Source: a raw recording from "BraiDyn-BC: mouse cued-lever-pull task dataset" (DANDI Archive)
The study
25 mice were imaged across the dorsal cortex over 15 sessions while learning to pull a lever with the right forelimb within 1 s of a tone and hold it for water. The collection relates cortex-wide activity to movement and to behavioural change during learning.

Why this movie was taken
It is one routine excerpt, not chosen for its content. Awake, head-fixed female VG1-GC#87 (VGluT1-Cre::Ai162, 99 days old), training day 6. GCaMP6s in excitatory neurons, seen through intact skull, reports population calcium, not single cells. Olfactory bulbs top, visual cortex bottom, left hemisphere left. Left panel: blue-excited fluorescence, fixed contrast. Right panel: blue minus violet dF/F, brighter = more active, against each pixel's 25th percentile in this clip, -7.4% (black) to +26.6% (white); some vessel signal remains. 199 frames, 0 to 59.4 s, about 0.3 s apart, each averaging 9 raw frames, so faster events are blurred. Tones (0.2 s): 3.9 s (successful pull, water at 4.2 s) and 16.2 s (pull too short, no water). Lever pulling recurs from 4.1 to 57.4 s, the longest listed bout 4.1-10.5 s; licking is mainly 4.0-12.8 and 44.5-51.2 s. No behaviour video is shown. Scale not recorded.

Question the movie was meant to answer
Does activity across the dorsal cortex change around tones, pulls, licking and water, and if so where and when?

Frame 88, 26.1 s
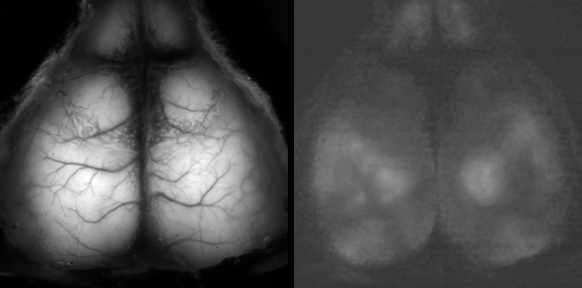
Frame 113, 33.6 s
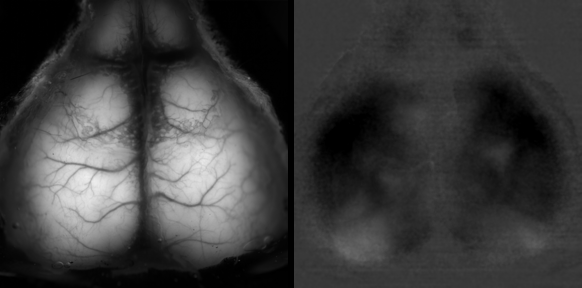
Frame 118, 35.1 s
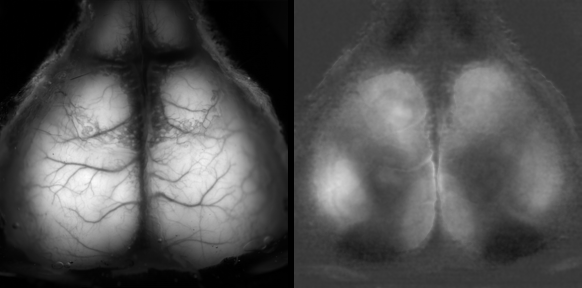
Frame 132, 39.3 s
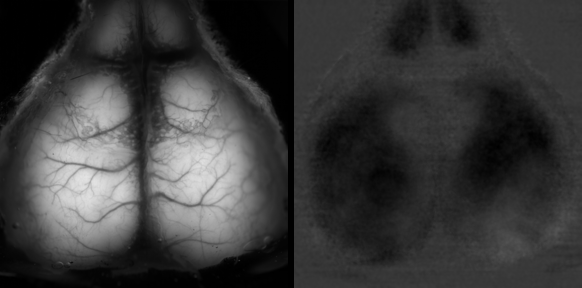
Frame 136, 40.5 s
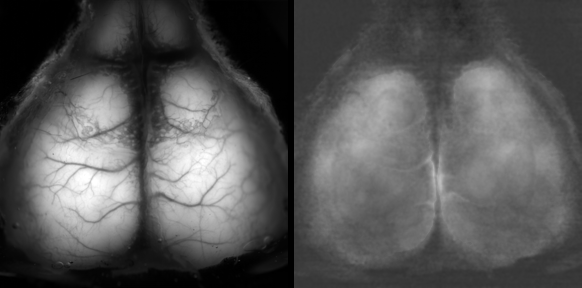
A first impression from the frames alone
Face and limb parts of the body map take turns, as near photographic negatives. Frames: at 25.2, 35.1 and 44.1 s the lateral ovals are bright while the central limb territory is dark or lagging. At 20.1, 55.8 and 57.6 s the limb patches and arms are bright and curve round a dim oval. The two patterns recur and look complementary. At 30.3 and 51.3 s both territories are active, so the exclusion is not absolute. Inference: whisking or sniffing before action may alternate with limb movement and feedback, or lateral inhibition may make neighbouring body-map sectors compete.

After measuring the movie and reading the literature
Whisker and limb cortex rise together, staggered
In this mouse the presumed whisker area and the limb area of the cortex both brightened at 13 of 17 lever pulls, with the limb area usually a fraction of a second later and then brighter, so the contrasting snapshots look like early and late moments of a shared event, although why they differ is untested.

The first reader saw the lateral ovals (presumed whisker cortex) and central limb patches as near negatives that take turns. Two of the tests this needs, whisking and limb movement from video, cannot be run here. The tests that can be run go mostly against it.

The snapshots are real. At 25.2 s the ovals stand at 16% and the limb patch at 0.5%; at 57.6 s the limb patch is at 9.4% and the ovals at 2.9%. But over the minute the regions are positively correlated (+0.73). Both rose at 13 of 17 pulls and at 21 of 33 in four other awake movies; only one region rose at 8 of the 50. At the limb's brightest, the oval was in its lowest quartile in 0 of 100 frames over five awake movies.

What differs is timing and size. The oval reached half-rise first at 16 of 17 pulls here, and the limb patch was the brighter at 1.2 s in 17 of 17. Elsewhere the counts are 22 of 29 and 26 of 33, with no oval lead in mouse #52 (3 of 7). The lead, about 0.15 s, is shorter than one frame and rests on interpolation. Limb brightness follows the load sensor more closely than oval brightness in five of five awake movies.

The reader's own test, removing the cortex-wide mean, does give a negative value (-0.29), which favours some opposition. In this movie it is weak: 19% of equally distant pixel pairs are as negative, it is -0.07 with delays allowed, and it differs between halves (-0.07, -0.60). In day 9 and mouse #78 it is strong and stable (-0.67, -0.55 with delays). Delay alone does not explain those two; unequal drive by movement could, and mild suppression is not excluded.

Could processing produce this? The uncorrected panel keeps the signs, and moving the discs or correcting for indicator decay keeps them in this movie. Averaging nine raw frames could hide alternation faster than 0.3 s. A one-minute excerpt per mouse-day cannot show how general it is, and the anaesthetised control is one movie of another mouse.

The dataset paper, the nearest I opened, describes shared onsets around pulls and lingering limb activity. What is left is an oval-to-limb order in a few clips; unread papers may hold it. I judge the exclusion claim over-read from snapshots, and the remainder ordinary movement activity. Cause is untested.

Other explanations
(1) Product of removing a shared mean. Main movie: 19% of matched pairs as negative, lagged regression gives -0.07. d9 and #78: only 4% and 7% as negative. The anaesthetised movie does not go negative, so not automatic. Partial contributor 0.5; sole cause in all movies 0.1.
(2) Competition between body-map sectors. Against: oval is in its lowest quartile in 0 of 100 limb-peak frames over 5 awake movies, limb in its lowest quartile in 1 of 100 oval-peak frames (d9). For: residuals in d9 and #78, and load relating oppositely to the two after global regression (d9 +0.82/-0.78; #78 +0.43/-0.59; #52 +0.42/-0.59; d2 +0.75/-0.35; but +0.73/+0.13 in the main movie). Suppression of a shared rise cannot be excluded without manipulation. 0.07.
(3) Whisking alternating with limb movement. Needs video; untested. Co-activation argues against strict alternation, not against a faster or partial one. 0.12.
(4) Processing. Same signs in the uncorrected blue panel in all five awake movies, so subtraction did not create it; blue alone still contains blood signal. 0.05.

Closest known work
Nearest, opened in part: PMC12307678, same dataset: shared onsets around pulls and longer-lasting limb activity. Left as new: only the measured oval-to-limb order and residual, in 5 awake clips from 3 mice, of small weight.
PMC5328594 (passages): spikes of barrel neurons map to barrel and motor cortex of both hemispheres, hindlimb used as reference region; seed maps after global subtraction. Same oval-frontal grouping; no pull task.
PMC9671502 (passages): self-initiated lever pulls; limb somatosensory cortex most informative, barrel analysed separately; no mutual exclusion in passages read.
PMC10986998 (passages): limb somatosensory cortex best separates moving from resting mice; locomotion, not pulls.
PMC7179949 (passages): bilateral upper-limb cortex locked to lever grab.
PMC12871110 (passages): recurring motifs around forepaw movement; no barrel-limb opposition in passages read.
Leads only, not readable: Vanni and Murphy 2014 (PMC6608481) and a remembered paper on cycling cortical modules (tried as PMC6596780); these could already contain the pattern.

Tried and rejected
Strict exclusion: rejected by raw correlation and peak-frame counts. Correction artefact: signs unchanged in the left panel. Slow indicator as the source of co-activation: simple exponential decay correction (0.5-1.5 s) kept raw r positive in all five awake movies, +0.34 to +0.80; it cannot recover changes faster than 0.3 s. Barrel identity from whisker stimulation: inconclusive. Residual turns weakly positive (about +0.2) at 1.2-1.8 s either way in the main movie, not pursued.
Limits: hand-placed 8 px discs, no atlas; 17 of 18 listed pulls in the main movie (49.6 s left out), hand-picked or grouped onsets in others; neighbouring windows overlap, so pull counts are not independent; a check used 16 pulls because its window was longer. All 10 searches used.

